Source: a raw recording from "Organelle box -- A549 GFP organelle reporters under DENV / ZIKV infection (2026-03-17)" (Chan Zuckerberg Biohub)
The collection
Live A549 human lung adenocarcinoma cells, each well carrying one GFP-tagged organelle marker, were imaged in 3D on a spinning-disk confocal in two uninfected wells, a Dengue well and a Zika well. For this marker there are 9 Dengue fields (well C1), 8 Zika fields (D1) and 18 uninfected fields (A1, B1).

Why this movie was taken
It is one Dengue field from well C1, part of a systematic time course and not chosen for what it shows. Left: GFP-tagged NPM1, a nucleolus marker, as a maximum projection that may not span the cells' whole depth; it is reduced in size, shown at gamma 0.7 with fixed contrast, and its brightest parts can saturate. Right: label-free phase, one plane, reconstructed from brightfield. Scale 0.353 µm per pixel. Five frames, at 0, 6, 12, 18 and 24 h after the first; filming began a few hours after virus was added, and the dose is not given. No channel reports which cells are infected. Cells can move, divide or detach unseen between frames. Bleaching, drift and focus are uncorrected. Fields of one well may overlap and are not independent replicates.

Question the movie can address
Do the NPM1 signal, the nuclei or the cells change over 24 h in a Dengue-exposed well, and if so, how does this compare with the uninfected and Zika wells?

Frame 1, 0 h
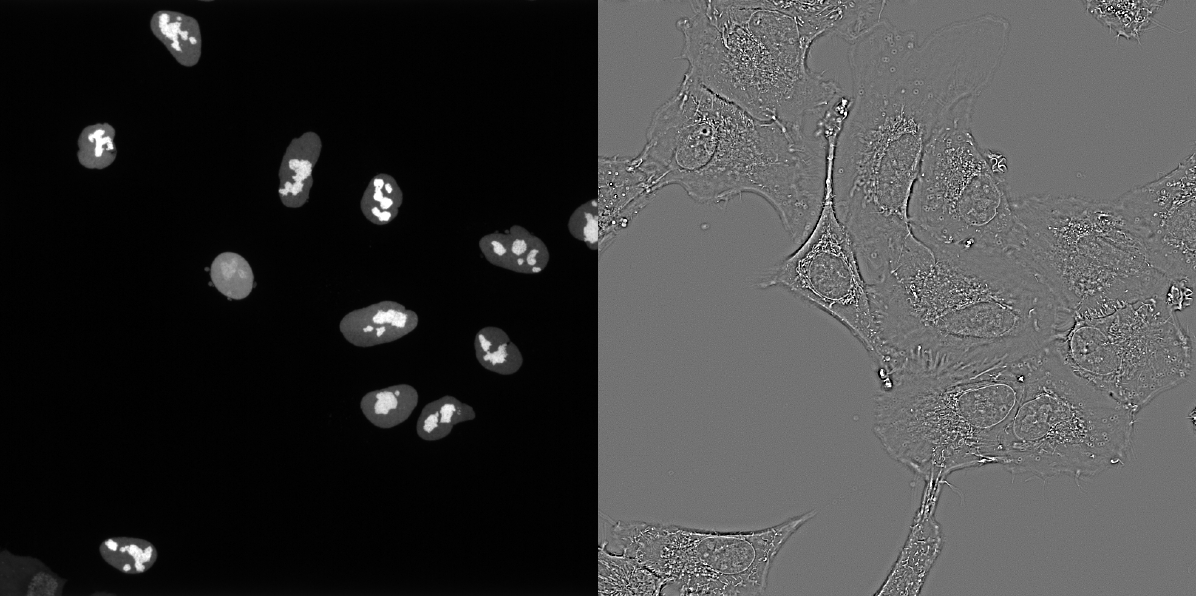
These A549 lung carcinoma cells carry GFP-tagged NPM1, a protein of the nucleolus's outer granular component, where ribosomal subunits are assembled. NPM1 pentamers condense there with ribosomal RNA and proteins while exchanging with a dilute nucleoplasmic pool, so the marker's distribution depends on ribosome production. In other work, NPM1 moves into the nucleoplasm under nucleolar stress (PMC5133708), and nucleoli disassemble in mitosis. Dengue copies its RNA on ER membranes in the cytoplasm, but some of its capsid protein reaches the nucleus and nucleoli (PMC3164731). The experiment asks whether exposure changes nucleoli, nuclei or cells over 24 h.

Hours after virus addition, most cells look to be in interphase: NPM1 fills one to several irregular, lobed bodies per nucleus above a weak nucleoplasmic pool, and the cells remain spread and attached. One narrow cell with long, thin processes differs: its nucleoplasmic NPM1 is stronger than its neighbours', its nucleoli are faint, and specks lie just outside the nucleus. Nucleolar stress or unusual tag expression could explain it; infection is possible but unreported, and similar nuclei occur in the uninfected wells. Another nucleus is lobed with nearby specks, yet keeps distinct nucleoli.

A cell cut off by the field's corner carries NPM1 through its cytoplasm and as many fine grains in its nucleus, with no full nucleolus. It has probably just divided and is starting to rebuild nucleoli.

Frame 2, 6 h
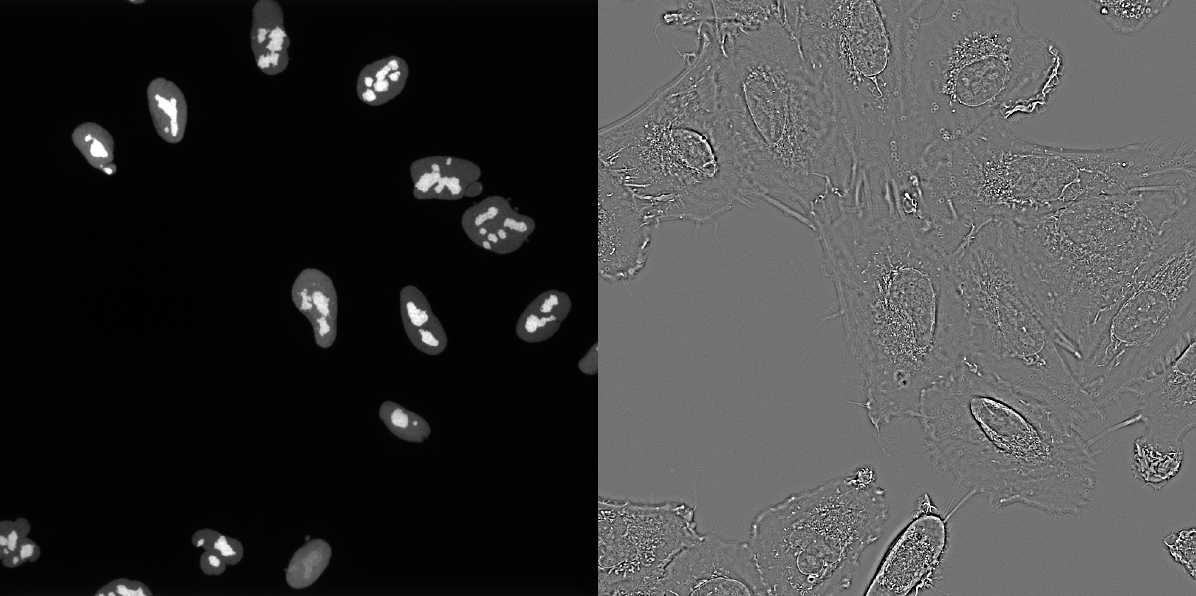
Most cells keep organised nucleoli while they crawl and rearrange. NPM1 still forms compact, lobed bodies above a weak nucleoplasmic pool, so there is no field-wide release of the kind reported under nucleolar stress. Differences in nucleolar number and outline probably reflect ordinary fusion and remodelling, but six-hour gaps and cell movement make most nuclei hard to match. The lobed nucleus with nearby specks probably persists, with several separate nucleoli.

A nucleus with diffuse NPM1 and faint nucleoli now sits in a compact, elongated cell at the sheet's lower edge. A narrow cell already lay there at 0 h with its nucleus outside the field, so this is probably that cell, now in view; the earlier diffuse cell would have had to crawl about 100 µm. The diffuse state therefore probably belongs to more than one cell.

Several nuclei are lobed or have small NPM1-positive bodies beside them, resembling blebs or micronuclei. Such defects can follow chromosome missegregation, plausible in aneuploid A549 cells. Uninfected wells show the same shapes at this time, so they need no viral cause. No cell is clearly in mitosis.

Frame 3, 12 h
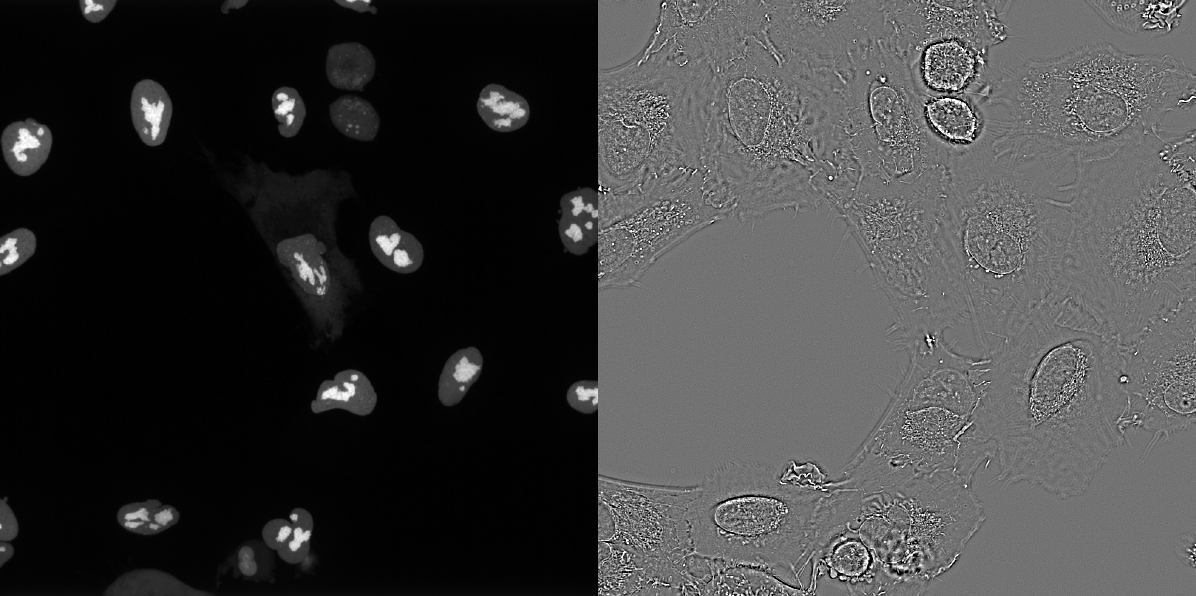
One cell has probably just divided. Two equally sized, rounded cells now touch near the top of the sheet, each with weak NPM1 throughout, a patch of fine grains on the side facing away from or toward its partner, and a few brighter foci, but no full nucleolus. This fits late mitosis or very early G1: in other work, NPM1 gathers in nucleolus-derived foci in the cytoplasm and prenucleolar bodies form in the daughter nuclei (PMC3347620). Another cell, cut off by the lower edge, is filled with even NPM1 and shows no nucleolus; it may be in mitosis, but too little is visible.

A spread cell beside the gap differs, with NPM1 faintly filling its cytoplasm while its blebbed nucleus keeps stronger signal, small foci and elongated, fragmented nucleoli. It may be a later G1 cell still gathering NPM1, or have a leaky nuclear envelope. Similar cells occur in the uninfected wells, so infection is not required.

Near the lower edge, a rounded, blebbing cell has weak cytoplasmic NPM1 and a small nucleus with faint nucleoli. It may be the diffuse cell of 6 h, which lay about 20 µm away, or a dying cell. Most other nucleoli remain compact, and the nucleus with surrounding specks probably persists. Spread cells argue against field-wide cytopathic collapse.

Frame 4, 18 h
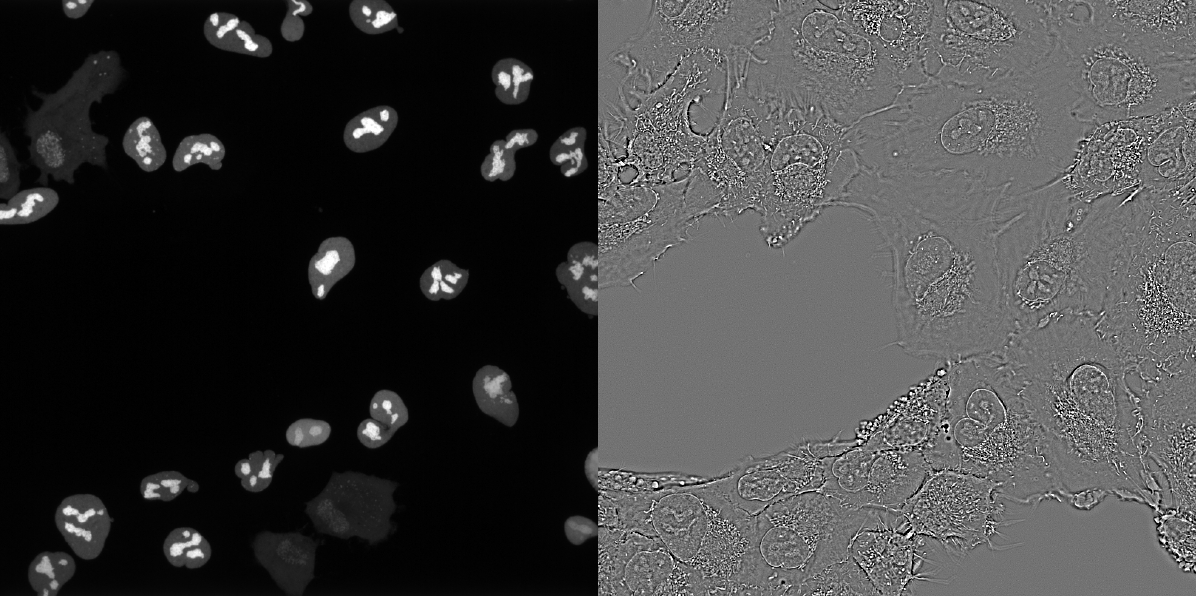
Several cells have probably just divided and are rebuilding their nucleoli, while most nuclei keep compact, lobed ones. Two adjoining cells in the lower sheet, and a spread cell with a dim neighbour at the field's edge, carry weak NPM1 through the cytoplasm. Their nuclei hold many fine grains instead of a full nucleolus, and small bright foci dot the cytoplasm. This is the expected early-G1 pattern: NPM1 in prenucleolar bodies within daughter nuclei and in nucleolus-derived foci outside them, which keep NPM1 into G1 (PMC3347620). Their pairing and respreading, spiky margins fit two pairs of daughters. Cell pairs with granular nuclei and faint cytoplasmic NPM1 also occur in the uninfected wells at this time, so this needs no viral cause. The spread cell is unlikely to be the cytoplasm-filled one of 12 h, which had full, elongated nucleoli.

A narrow, beaded cell bordering the gap has NPM1 diffuse in its nucleus with faint nucleoli, resembling cells at 0 and 6 h, so that state recurs, though perhaps not in one cell.

The rounded pair is gone, probably respread. More nuclei occupy the field, through division and perhaps immigration, several of them lobed or closely paired. The sheet remains attached, without widespread collapse.

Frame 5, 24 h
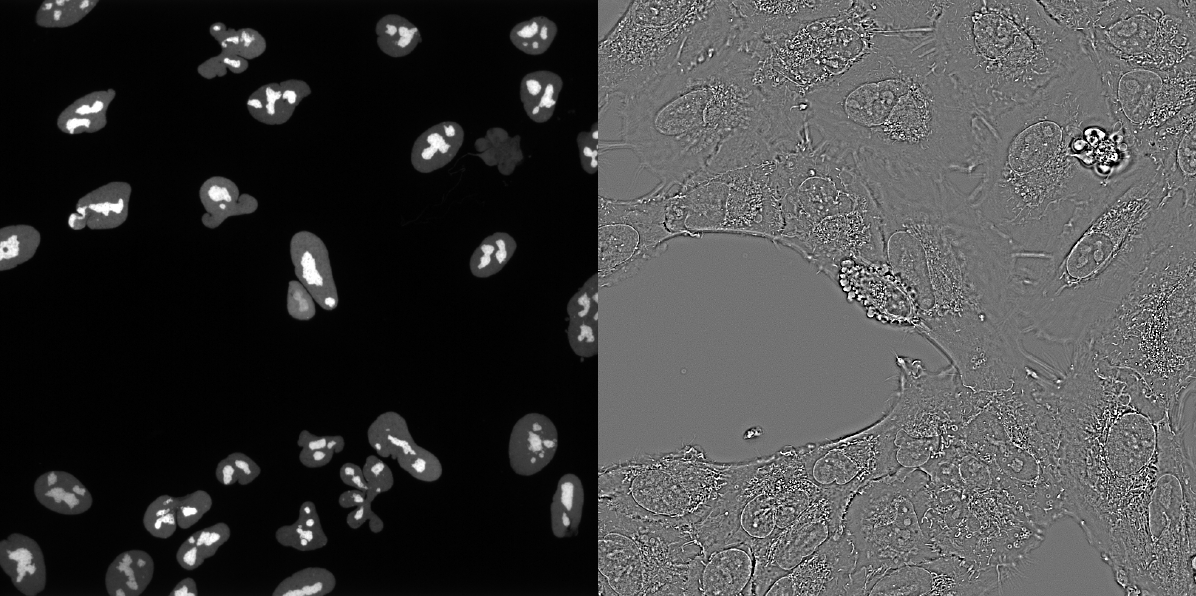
Most cells still concentrate NPM1 in compact nucleoli, and the cells that carried it through their cytoplasm at 18 h are no longer seen. Near both former positions are nuclei with distinct nucleoli, including a cluster of lobed nuclei in the lower sheet. This supports the reading that both pairs were daughters in early G1, which have since reimported NPM1 and rebuilt nucleoli. The matches are uncertain, and cells may have left.

One cell in the upper sheet has broken into a cluster of rounded, refractile blebs with dim, diffuse NPM1 and no nucleolus, trailing thin fibres left as it retracted, an appearance typical of apoptosis. Dengue could contribute, but a similar refractile, broken-up cell is present in an uninfected field at the same time.

The compact, blebby cell with faint nucleoli has probably crawled about 50 µm along the gap edge, suggesting a lasting state. Lobed nuclei remain common, about a third of those measurable, and one extends a nucleolus into its bleb; the uninfected fields examined hold a similar share at this time. Nothing indicates field-wide nucleolar stress, and nothing here sets this field apart from the uninfected ones.

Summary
NPM1 condenses with ribosomal RNA and proteins in the outer nucleolus, where ribosomal subunits are assembled, and exchanges with a dilute nucleoplasmic pool. Most cells kept this organisation for 24 h, with compact, lobed nucleoli in every frame. The cells crawled and rearranged, and the nuclei in the field rose from about a dozen at 0 h to nearly thirty at 24 h, through division and perhaps immigration. Cells that had probably just divided appeared at 0 h (one, at the corner), 12 h (a rounded pair) and 18 h (two spread pairs): NPM1 filled the cell, with fine grains or foci and no full nucleolus. None was seen at 24 h, when nuclei near the 18 h positions had distinct nucleoli. A 12 h cell with cytoplasmic NPM1 but elongated nucleoli may have been later in G1 or had a leaky nucleus. Diffuse nuclear NPM1 recurred in narrow or blebby cells at 0, 6, 18 and 24 h, probably also in a rounded cell at 12 h. One cell at 24 h looked apoptotic. The sheet stayed attached and cell-free area fell from nearly half the field to about a seventh.

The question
Within this Dengue-exposed field, all five frames argue against field-wide loss of NPM1 from nucleoli, and growing crowding argues against general cytopathic collapse. Compared with three uninfected fields from both wells, no difference was found. Nucleolar-to-nucleoplasmic NPM1 contrast stayed near 5 to 6 here and was 4.4 to 6.3 in those fields at 24 h. Nuclei roughly doubled in both. Strongly lobed nuclei rose from 0 of 11 to 7 of 21 here and from 2 of 27 to 19 of 64 in the uninfected fields, so lobing goes with time or crowding, not clearly with Dengue. A second Dengue field agreed (9 of 28 at 24 h). One Zika field had more lobed nuclei (14 of 25) and more broken-up cells, but it began more crowded, and one field cannot establish a Zika effect. These are few, possibly overlapping fields, and touching nuclei blur the counts. Without an infection reporter, no difference could also mean few cells were infected.

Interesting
1. Many nuclei are lobed or blebbed, some with nucleoli inside the lobes (6, 18, 24 h). Missegregation, weak lamina or crowding could cause this. The late increase is measured but also occurs without virus. Blind scoring of all fields at matched density, with lamin and viral antigen staining, would test whether Zika adds to it.

2. Diffuse nuclear NPM1 with faint nucleoli recurs in narrow or blebby cells. It probably occurs in more than one cell, and in uninfected wells too, so unusual tag expression or reduced rRNA synthesis is likelier than infection. Nascent RNA labelling and endogenous NPM1 staining would separate these.

3. Cytoplasmic NPM1 with grainy nuclei probably marks early G1 (likely), as cytoplasmic foci keep NPM1 into G1 in other work (PMC3347620). The 12 h cell with full nucleoli could be a later step or a leaky nucleus (a guess). Imaging every 5–10 minutes with a DNA dye and an import reporter would show whether mitosis or rupture comes first.

